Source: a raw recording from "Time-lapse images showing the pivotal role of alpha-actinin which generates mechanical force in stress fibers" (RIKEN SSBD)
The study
The authors reduce the actin crosslinker alpha-actinin in mouse C2C12 myoblasts with an shRNA against all four isoforms (a knockdown, not a knockout) and compare them with cells expressing a non-targeting shRNA. The collection holds confocal movies of stress fibers, FRAP of GFP-actin, and 4-hour migration movies on glass or 2.3 kPa polyacrylamide gel.

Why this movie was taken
It is one of several single-cell migration recordings of knockdown cells on fibronectin-coated glass, to be compared with control cells and with the soft gel. Cells were seeded sparsely and grown overnight. Grey is phase contrast (37 C, 5% CO2); there is no fluorescence, so neither alpha-actinin nor stress fibers are labelled. One panel, 25 frames, 10 min apart, 0 to 240 min; 0.441 µm per pixel, field 353 x 265 µm. No stimulus or drug is recorded. One of seven focal planes, 2 µm apart, is shown throughout. Contrast is fixed, bright halos can clip, and drift is not corrected. Stationary blurred rings and whole-field brightness changes are probably instrumental (inferred).

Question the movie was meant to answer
How do the shape and position of alpha-actinin knockdown cells on glass change, if at all, over 4 hours?

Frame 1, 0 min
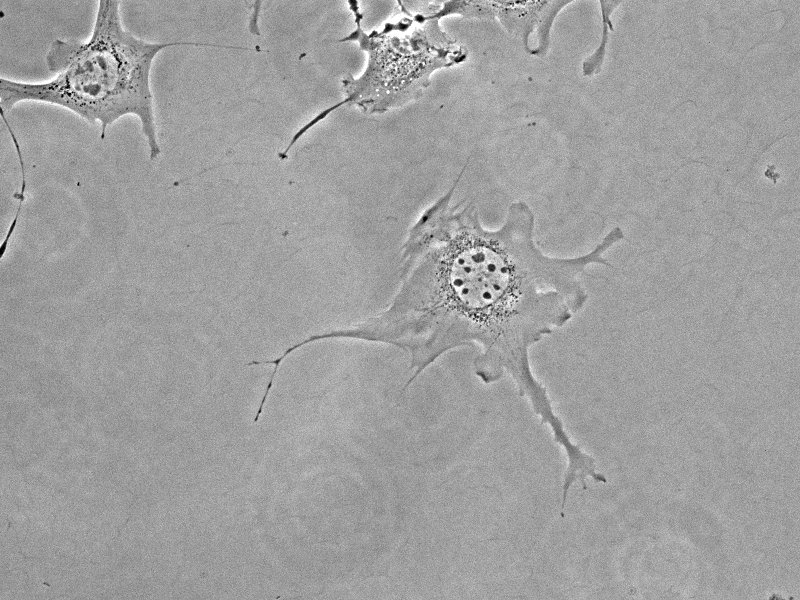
The central myoblast is an interphase cell, well spread and pulled in several directions at once, with no single front. A crawling myoblast normally pushes its edge out by actin polymerization, grips fibronectin through integrin adhesions, and contracts myosin-bearing actin bundles to move its body and free its rear. Alpha-actinin crosslinks actin filaments in stress fibers and links actin to adhesions, so depleting it tests whether the cell can still build and pull on these structures coherently on a stiff surface. Phase contrast shows only the outcome, in shape and position.

Here the cell spans roughly 180 µm. It extends a thin, forked process and a thicker arm with a splayed tip, plus a shorter arm and broad lobes on other sides. Smoothly concave edges between these arms suggest that the margin is under tension between anchored points, so some contractility probably remains. Dark, uneven folds along one margin look like ruffles. The large, flat nucleus holds many dense nucleoli, and granular organelles crowd around it.

Neighbouring cells are also branched, and one carries a narrow, dense process that may be a retracting tail. One frame cannot show which arms are advancing, or whether the knockdown causes this shape.

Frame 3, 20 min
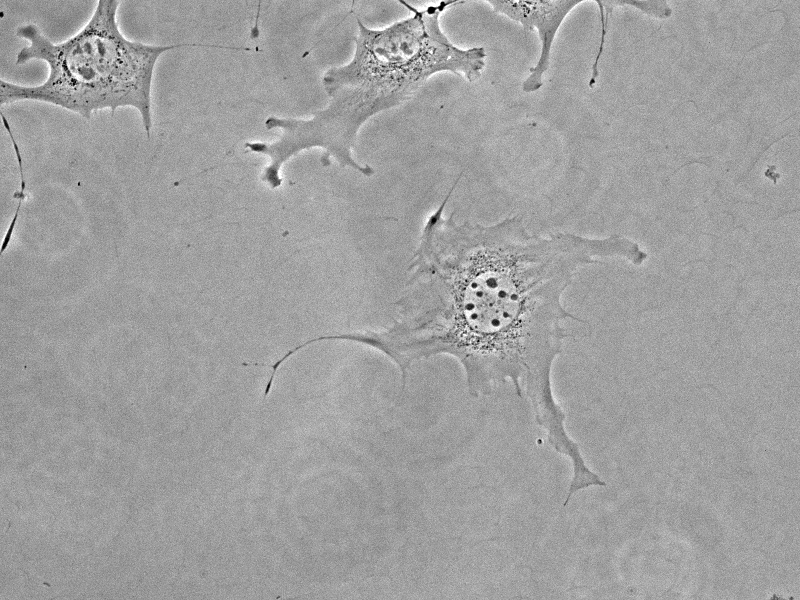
The myoblast is remodelling its whole margin and shifting its body, so alpha-actinin depletion has not stopped protrusion or traction. The nucleus and its surrounding organelles move together about 12 µm, mainly toward the thick arm, while fixed debris stays put, so this is not stage drift. The cell fills the bay between its lobe and the short arm with thin lamella, then lengthens that arm, probably by actin polymerization at new adhesions. The thick arm's tip collapses to fine strands by 10 min and re-spreads by 20 min, suggesting local adhesion turnover. The forked process shortens at its tip. Behind the moving nucleus, the margin draws in around a thin pointed strand that was already there at 0 min; its tip shifts only a few micrometres, so it is probably anchored and may be a retraction fibre. Actomyosin tension probably drives this, though myosin is not seen.

The neighbour's dense process, which I suggested was a retracting tail, has instead become a broad protrusion that splits into several ruffled lobes. Without a control, none of this can be assigned to the knockdown.

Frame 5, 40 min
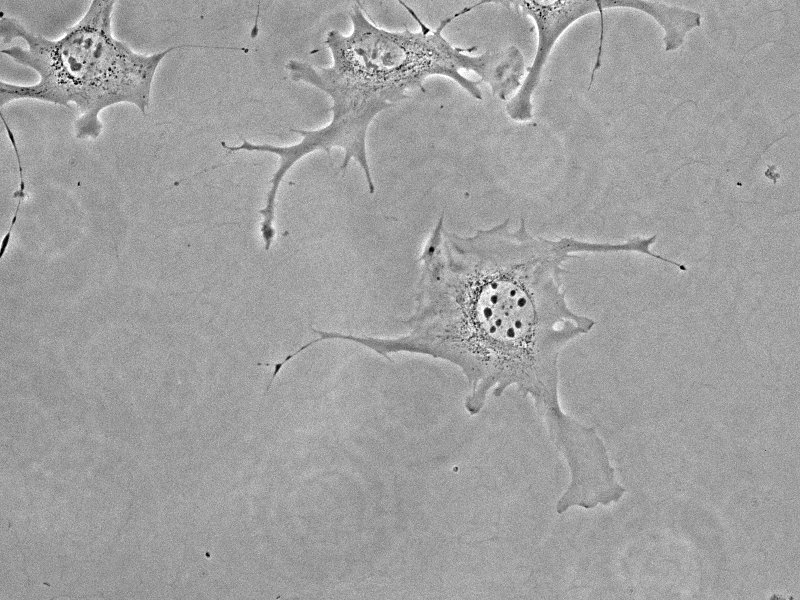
The myoblast is concentrating its broad protrusion in the thick arm, which spreads from a narrow stalk into a flat lamella with a wide, ruffled front, probably through branched actin polymerization and new adhesions. The nucleus and surrounding organelles advance about 7 µm further toward that side, mostly in the first 10 min. The nucleus also turns: its nucleolar pattern rotates about a quarter turn. In other cells, dynein and actin linked to the nuclear envelope can drive such rotation, but neither is visible here.

Elsewhere, the cell draws in. The arm lengthened earlier thins to a strand while its tip pushes out a fine, beaded extension. The forked process straightens between the body and a bend, as if pulled taut, while its far end stays attached. The retraction fibre behind the nucleus shortens, supporting rear withdrawal. A small new protrusion between the two leading arms shows that side competition persists.

The neighbour's lobes narrow into long branches, so switching between spreading and thinning is not unique to this cell.

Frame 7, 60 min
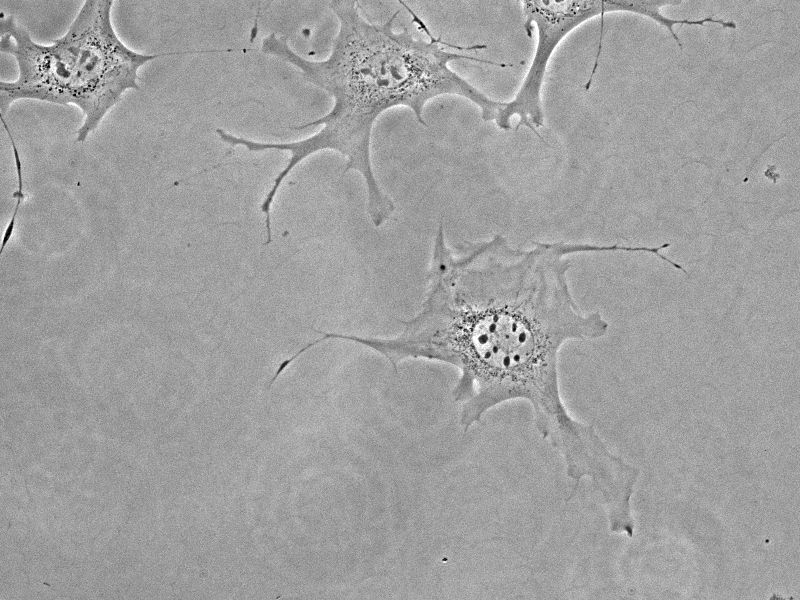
The myoblast keeps advancing as a unit, so its pulling and front remain productive despite the knockdown, but its rear does not keep up. The nucleus and surrounding organelles travel about 12 µm toward the leading-arm side, a little faster in the second half, and the nucleolar pattern keeps its orientation, so the earlier rotation has stopped. The margin behind them gives way much less, leaving a longer stretch of thin, folded lamella with fine streaks. Its adhesions probably still hold, so the body is being pulled forward faster than the rear releases.

The leading arm loses its broad front by 50 min: one corner withdraws while the other extends about 20 µm to a narrow, dense tip. The small protrusions beside it become a lamella whose edge then bows inward between corners, consistent with tension. The strand-like arm thins further, while the short side arm sharpens and then re-spreads.

By 60 min, two neighbours meet at their branch tips; phase contrast cannot distinguish adhesion from overlap.

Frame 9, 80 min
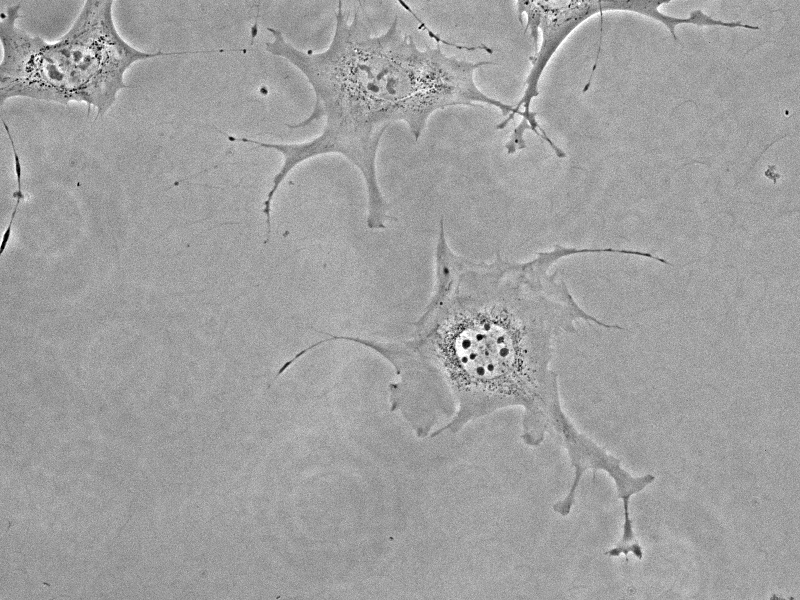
The myoblast is changing direction: its nucleus and organelles move about 9 µm, at a steady pace, toward the gap between the thick arm and the forked process rather than along the thick arm. There, the small protrusions merge into a broad, thin lamella with a ruffled corner, whose edge reaches about 30 µm outward by 80 min. New adhesions under it probably take up traction, though displacement alone cannot show where force is applied. The nucleolar pattern turns by roughly 17 degrees, in the opposite sense to the quarter turn seen by 40 min. The nucleus is therefore not being driven steadily one way round; the balance of forces on it probably changes as the cell re-orients.

Competing fronts narrow. The thick arm's lamella draws into branches, while one tip extends on a thin stalk and splays again. The short side arm tapers and the strand-like arm loses its fork.

The rear now partly catches up: its margin retreats by about 8 µm and its folds smooth out, but the retraction fibre keeps its anchor. Release is therefore local.

The neighbours' branches stay in contact, and some extend past the meeting point, so contact has not stopped protrusion there.

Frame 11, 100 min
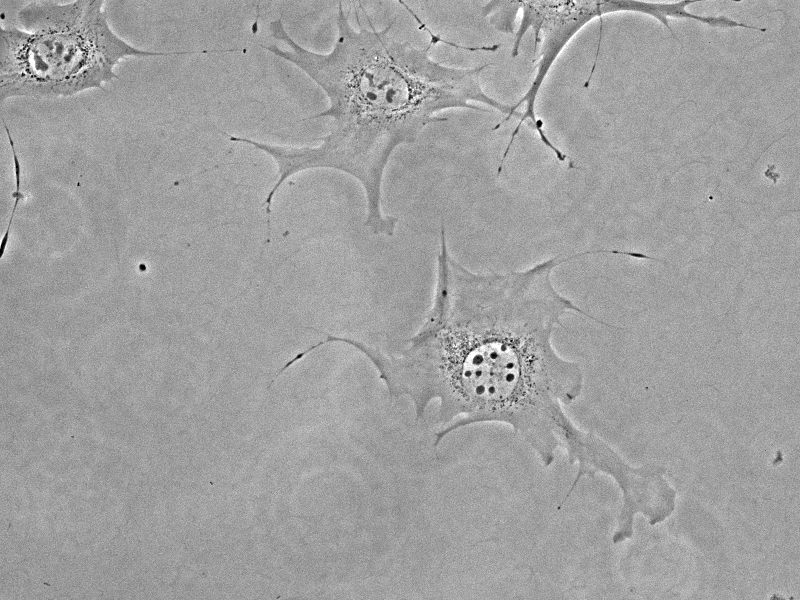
The myoblast abandons the front it had just built and puts its spreading back into the thick arm, so the redirection I described at 80 min was brief. The new lamella beside the forked process opens a gap by 90 min and shrinks to short points with inward-bowed edges by 100 min. Its adhesions were probably too weak or short-lived to hold against tension, though reduced actin assembly could also explain the loss.

Meanwhile, the thick arm fills in between its branches, withdraws its stalked tip and re-forms a broad, ruffled front. A ruffled lobe also grows beside it. The nucleus and organelles still advance about 10 µm, away from the retraction fibre, and the nucleus turns roughly 15-20 degrees, mostly in the first half.

The rear margin draws in about 5 µm, while the retraction fibre stays anchored and a dense inclusion within it moves bodyward. The strand-like and short side arms thin further. The contacting neighbour's branches collapse to beaded strands. Alpha-actinin depletion therefore still permits movement, but without a control this front switching cannot be assigned to it.

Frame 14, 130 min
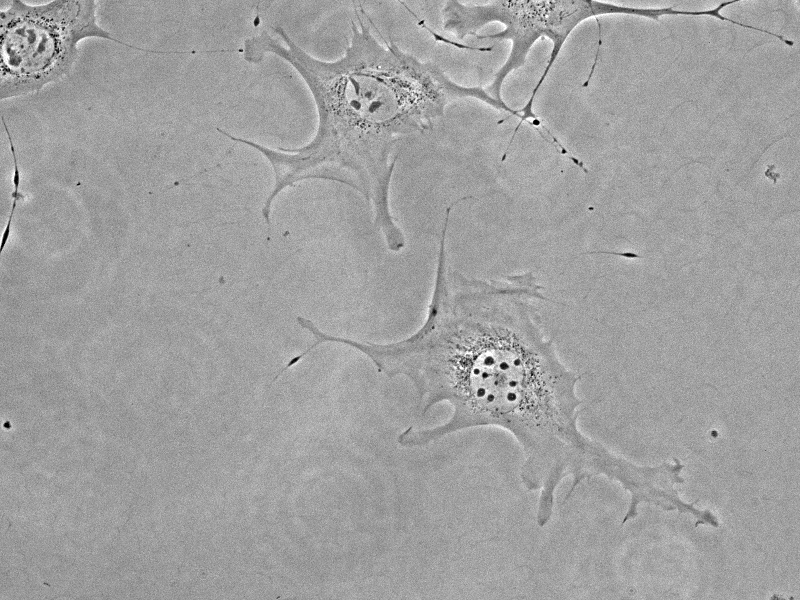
The myoblast slows its body while its edges stay active, so protrusion and net translocation are temporarily uncoupled. The nucleus and organelles drift slightly back by 110 min, then recover, ending only about 5 µm toward the thick arm, mostly in the last 10 min. The nucleus turns roughly 25 degrees, mainly after 110 min. This continues the reversed rotation, so most of the quarter turn made by 40 min is now undone.

The thick arm's broad front breaks into spikes by 110 min, re-forms, then narrows again, its tip gaining about 20 µm overall. The side between the thick arm and the forked process regrows a lobe about 15 µm long, so that side was not lastingly abandoned at 100 min.

The strand-like arm has separated by 120 min: its dense bead stays on the glass while the cell margin withdraws. The thread probably broke under tension before its adhesion released. The retraction fibre is not simply a passive tether: its tip lengthens and briefly flares at 110-120 min, so it can still protrude, while its inclusion moves about 9 µm bodyward. The forked process also regrows a branch at its bend.

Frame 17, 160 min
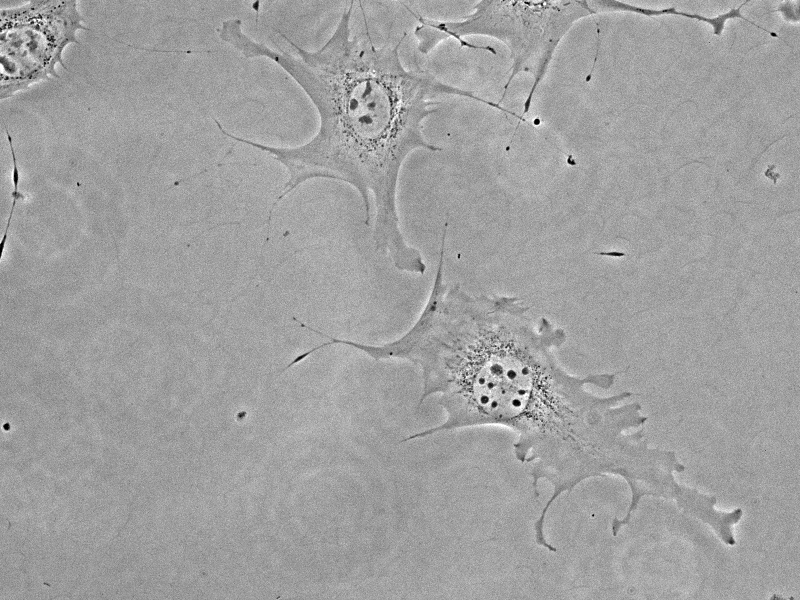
The myoblast turns its thick arm into a broad lamella continuous with the body, so its actin can still build a wide front after depletion. A ruffled lobe enters the concave bay along one side of the arm by 140 min, and lamella fills the bay by 150 min, advancing the edge roughly 25 µm. By 160 min that edge splits into fingers separated by clefts, probably because adhesions held at the tips while the membrane between them withdrew. The arm's tip forks, thins, then re-spreads, gaining about 10 µm.

Organelles now trail into the arm in rows, perhaps along microtubules, which suggests stronger polarity than before. The nucleus slips back slightly, then advances, netting only about 5 µm, and it rocks about 12 degrees one way and back, with no net turn. Protrusion therefore still outpaces translocation.

Away from this front, processes narrow: the retraction fibre loses its long curved tip, although its inclusion stops moving bodyward, and a neighbouring cell's blunt arm extends about 14 µm toward it. The beaded branch where the neighbours crossed also breaks up by 160 min, leaving compact pieces on the glass, so shedding of process ends is not peculiar to the central cell.

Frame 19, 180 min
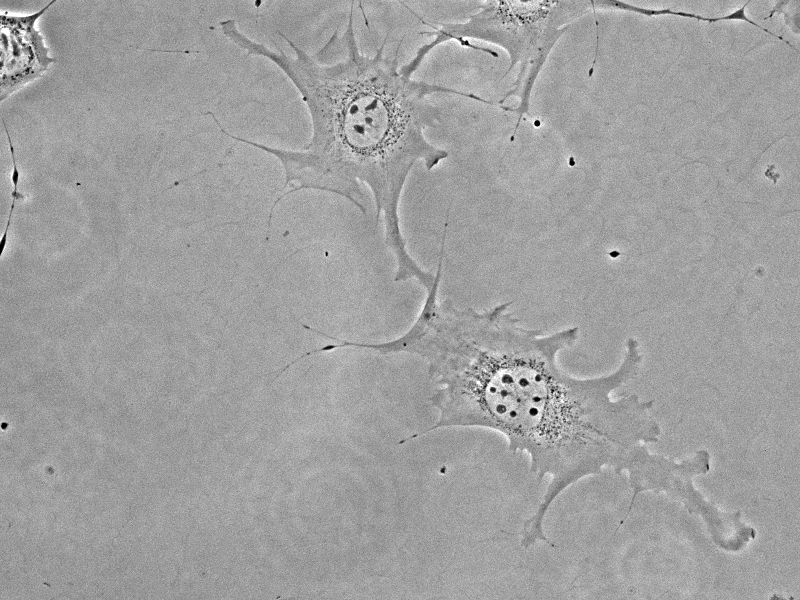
The myoblast moves its body again while its broad front breaks up, so translocation partly catches up with the earlier spreading. The nucleus and organelles advance about 7 µm toward the thick arm, mostly before 170 min, with almost no nuclear rotation. The organelle rows beyond the nucleus become a more compact group, so the stronger polarity I inferred at 160 min has not clearly persisted.

By 170 min, lamella fills several clefts beside the arm and the arm's tip collapses to spikes. By 180 min the tip re-spreads, but a deep bay bows inward beside a long finger and the outer arm narrows, probably because tension pulls the edge between adhesions. Of the two branches opposite, one thins and then widens; the other shrinks to a thread.

The forked process's dense swelling moves about 12 µm bodyward, leaving a thin strand, consistent with local retraction. The neighbour's arm reaches the retraction fibre by 170 min and remains there, without evident withdrawal; phase contrast cannot distinguish adhesion from overlap.

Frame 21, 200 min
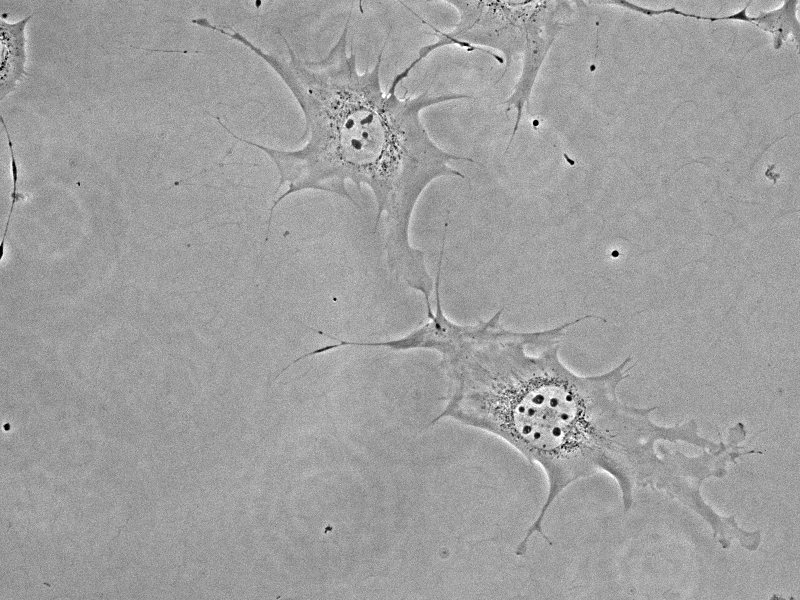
The myoblast makes its largest move so far, and its rear follows, so after depletion it can still couple traction to rear release. The nucleus and organelles travel about 16 µm toward the thick arm, roughly three-quarters of it in the first 10 min, with little rotation. The trailing corner withdraws about 16 µm and the ruffled rear margin tightens into smooth concave arcs, as expected if adhesions there yield to actomyosin tension.

The thick arm's tip does not lead this move: it collapses to spikes by 190 min, then re-spreads near its old position. A lobe beside it spreads wide by 190 min, then becomes ragged and spiky, so frontal lamella remains short-lived. On the opposite side, a blunt process lengthens about 14 µm into a thin one.

The retraction fibre's base thins and its inclusion shifts bodyward. The neighbour's arm narrows to a strand ending at this base, which fits a tethered contact under tension, though overlap remains possible.

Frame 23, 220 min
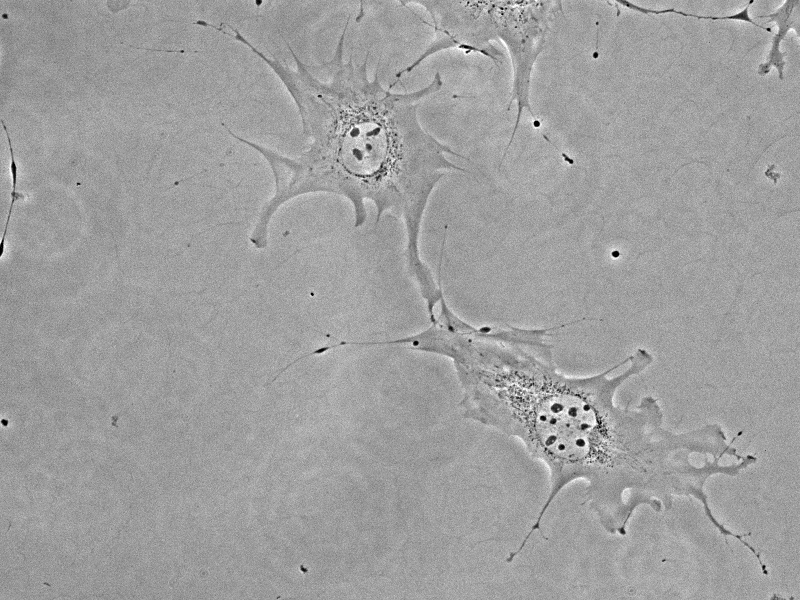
The myoblast keeps its body moving while it switches from a spiky to a sheet-like front, so front and rear remain coupled. Its nucleus advances about 10 µm toward the thick arm in two similar steps, with little net rotation. The rear organelles barely follow and collect in a wedge behind it, so the two no longer move closely together as they did earlier; probably the nucleus is pulled or pushed forward past them. A dent also deepens in the forward nuclear edge, suggesting local mechanical load.

The thick arm's tip extends about 15 µm, then thins to a beaded strand. Beside it, ragged fingers that have already fused around a few small gaps give way by 220 min to broader lamella, probably as actin-driven edges bridge them. Branches opposite also splay into blunt, ruffled ends.

The trailing corner withdraws about 13 µm, mostly by 210 min, leaving a crumpled margin consistent with adhesion release. More dense inclusions appear near the retraction fibre, and the neighbour's narrowed arm stays in contact there.

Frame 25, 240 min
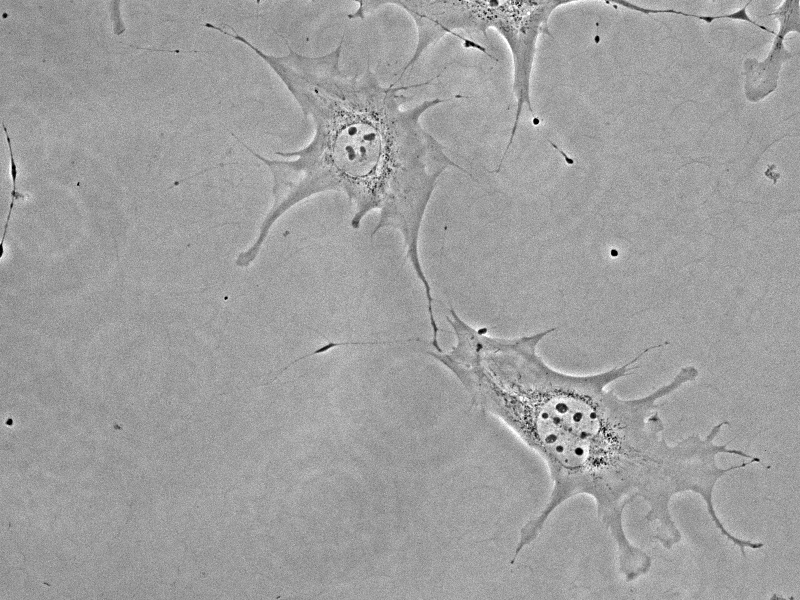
The myoblast nearly stops moving its body, with the nucleus shifting by no more than about 2 µm and rocking back by roughly 12 degrees, while its rear tightens and its front keeps remodelling. The loose rear margin draws into a smooth concave arc by 240 min, consistent with adhesion release under actomyosin tension. The retraction fibre withdraws: by 240 min its small terminal bead is left on the glass about where it was, but no continuous strand joins it to the cell, so the tip adhesion probably outlasted the strand. The thread to the forked process's dense swelling also becomes almost invisible, and phase contrast cannot show whether it has broken. The neighbour's arm thins to a strand but still reaches this corner.

The front's gap-filled lamella breaks into fingers by 230 min, so the sheet-like state was brief. The thick arm's tip withdraws about 16 µm, then partly re-extends, while blunt processes lengthen roughly 20 µm on both sides. The dented nuclear edge persists, with organelles packed beside it.

Over 4 hours, the nuclear steps between successive frames total roughly 105 µm of path, for about 77 µm of net displacement, mainly toward the thick arm. The depleted cell therefore migrates despite unstable protrusions; whether knockdown alters its speed or persistence requires controls.

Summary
The myoblast crawls by extending actin-rich edges, gripping fibronectin and pulling its body forward as its rear releases. At 0 min it spreads in many directions. By 60 min its nucleus has advanced about 29 µm, mainly toward the thick arm, while the rear lags. From 60 to 100 min a second front beside the forked process grows and collapses. From 100 to 160 min the body nets only about 9 µm while edges remain active; the strand-like side arm breaks off by 120 min, and broad lamella fills beside the thick arm by 150 min. From 160 to 220 min the body advances again, fastest at 180-190 min (about 11 µm in 10 min), and the rear follows. By 240 min movement nearly stops, with most protrusions forward of the nucleus and a smooth, compact rear.

Concave margins and rear withdrawal fit actomyosin tension acting between adhesions, though neither was labelled.

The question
The movie clearly shows that this knockdown cell changes both shape and position. Between 0 and 240 min its nucleus moves about 77 µm net, against roughly 105 µm of summed 10-min steps, so its course is fairly direct (ratio about 0.7). Its speed varies: the frames at 0, 60, 130, 180 and 240 min show early movement, a slower middle and renewed advance. Its shape changes from radially branched to more front-rear polarized, while individual fronts form and collapse within 10-30 min.

The movie cannot say what alpha-actinin depletion causes: it follows mainly one cell and shows no knockdown level. Sister recordings on glass urge caution. The central cells of three other knockdown recordings move roughly 5-10, 35-45 and 45-50 µm net in 4 h, and two control cells roughly 20 and 40 µm; a third control cell divides instead. This cell is the farthest traveller of these few, not a typical one, and the groups overlap. Other work does not settle the expected direction either: depleting all isoforms speeds actin and myosin flow along stress fibers and softens them (PMC11347286), whereas knocking down alpha-actinin-4 in lung fibroblasts raised traction yet slowed migration (PMC2978680). The movie answers the descriptive question, but not the causal one.

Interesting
1. *Cell remnants.* The bead separated by 120 min is tailed at 130 min, compact at 180 min and round at 240 min. The forked process's swelling stays behind on a thin strand, the retraction fibre leaves its terminal bead, and a neighbour's crossed branch breaks into pieces by 160 min. Tension may outpace adhesion release. Separation is clear; the cause is uncertain. A control cell also withdraws from a dense bead that rounds up on a faint strand, so such remnants are not specific to the knockdown. In other cells, smaller vesicles called migrasomes form on retraction fibers and are left behind (PMC11473597), but nothing here identifies these pieces as such. Membrane and paxillin imaging, with counts in many control cells, would test whether depletion makes them more frequent.

2. *Contact and movement.* The neighbour's arm reaches the rear by 170 min, shortly before the largest advance. Contact might bias migration away from it, but this is weak evidence: the cell was already heading roughly that way in the first hour, and the neighbour's own nucleus moves toward the contact rather than away. Cadherin imaging, cutting the arm and many encounters would test this.

3. *Nuclear mechanics.* The nucleus makes about a quarter turn one way between 20 and 40 min, then turns slowly back by about 70 degrees by 130 min, and afterwards mostly rocks by 10-15 degrees; its nucleoli end almost in their starting orientation. Its forward edge is clearly dented by 220 min. A turn that unwinds fits changing forces on the nucleus, or an elastic link to the cytoskeleton, better than a motor driving it steadily round; smaller swings as the cell polarizes might mean tighter coupling. The motion is well supported, the mechanism speculative. Labelled nuclei, actin and microtubules, with LINC-complex or dynein disruption, would test it.

